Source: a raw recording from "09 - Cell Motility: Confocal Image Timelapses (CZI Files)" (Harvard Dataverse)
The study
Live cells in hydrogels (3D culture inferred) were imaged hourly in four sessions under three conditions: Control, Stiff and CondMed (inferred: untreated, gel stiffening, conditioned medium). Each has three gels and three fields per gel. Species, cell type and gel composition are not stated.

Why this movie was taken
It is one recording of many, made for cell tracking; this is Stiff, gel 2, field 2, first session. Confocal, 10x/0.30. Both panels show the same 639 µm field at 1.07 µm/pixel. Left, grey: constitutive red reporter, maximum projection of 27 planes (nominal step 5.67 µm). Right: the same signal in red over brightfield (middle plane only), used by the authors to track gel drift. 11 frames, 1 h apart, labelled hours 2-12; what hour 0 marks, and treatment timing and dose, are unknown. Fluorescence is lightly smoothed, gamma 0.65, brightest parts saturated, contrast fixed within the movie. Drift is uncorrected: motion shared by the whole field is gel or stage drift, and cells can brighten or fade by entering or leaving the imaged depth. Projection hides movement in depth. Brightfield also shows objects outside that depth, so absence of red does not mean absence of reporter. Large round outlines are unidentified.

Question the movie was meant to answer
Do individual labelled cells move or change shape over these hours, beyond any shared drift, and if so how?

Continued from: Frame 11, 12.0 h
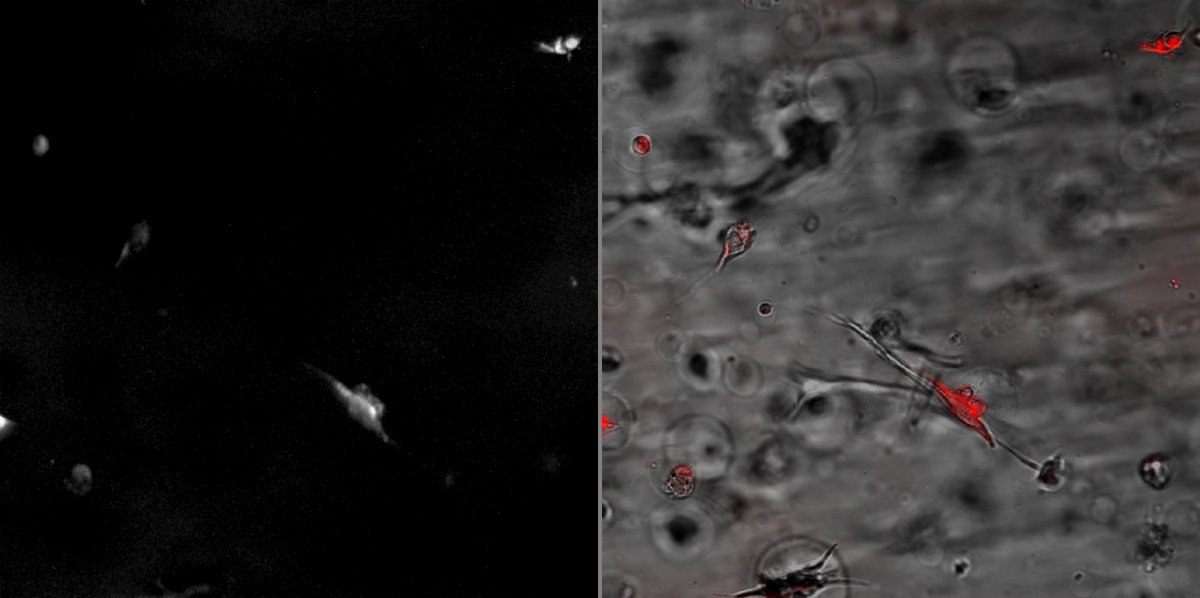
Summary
Embedded cells in this gel probably extend arms by actin polymerisation, grip the matrix and pull with actomyosin. Here, labelled cells turned over arms without clearly moving their bodies. The gel carried everything about 42 µm overall, mostly at 2-6 h, with large steps at 2-3 h and 5-6 h, and stretched by less than 1%.

The central cell kept its long arms from 2 to 12 h. One tip gained perhaps 5-10 µm by 7 h, and a front spur grew at 4-10 h to about 15 µm longer, then shortened by about 20 µm at 11 and 12 h. The teardrop cell kept its tail. The brightest cell had an inward arm at 2-4 h, pulled it in at 5 h, re-extended it at 6 h, partly withdrew it at 7 h, pushed it out again at 8 h and held it to 12 h. The lower-edge cell lost about 20-25 µm of a side process at 3 h and regained it at 7 h. Round cells never spread.

Such behaviour is not unusual or peculiar to stiff gels. In soft collagen, fibroblasts generate force by extending and retracting processes on the spot and rarely migrate in the first 16 h (PMC2764386); in fibrin, fibroblasts cycle protrusions while their bodies stay put, perhaps because traction is poorly transmitted (PMC4623072). The cells here are of unknown type, so balanced grip, weak grip and confinement all remain possible.

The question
The movie answers this partly. Some labelled cells clearly change shape beyond drift: the brightest cell at 5, 6, 7 and 8 h is the best evidence. None clearly migrates. From 2 to 12 h, the central and teardrop cells' bodies stay within about 2-3 µm of their drift-predicted places, and the near-still gel at 8-12 h makes a good test. Travel in depth and changes between hourly frames could be missed. Few cells are labelled, and the left-edge and lower-edge cells are increasingly cut off. In two Control fields from the same session, elongated labelled cells also kept their bodies within about 5 µm wherever this could be judged, so these fields give no sign that stiffness is what holds the cells in place. Three fields cannot settle it.

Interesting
1. In the brightest cell, arm and body change in opposition: the rounded lobe swells when the arm shortens at 5 and 7 h and shrinks when it re-extends at 6 and 8 h. The cell's contents probably shuttle between them until the arm holds. I am fairly sure of the cycle and less sure of the exchange, because the label saturates. Faster imaging with actin and adhesion reporters, plus bead-based traction measurements and myosin inhibition, would test the cause.

2. The central cell's arm reaches the small, weakly labelled cell in all the frames shown, from 2 to 12 h. It could be a cell-cell adhesion, or merely overlap. The lasting association is clear; contact is not. High-resolution stacks with membrane and cadherin staining, or laser cutting of the arm to look for recoil, would test it.

3. Two blurred, apparently unlabelled dark bodies are among the most active objects. The one below the teardrop cell ends about 20 µm from its drift-predicted place, with large steps at 7 and 11 h in sharply different directions. The one below the granular round cell repeatedly changes outline without moving, rounding at 5 h and sending out arms at 6 h. Both may be live cells outside the imaged depth; the changes are moderately certain, their identity is not. Brightfield stacks with a live nuclear dye and viability stain would test this.

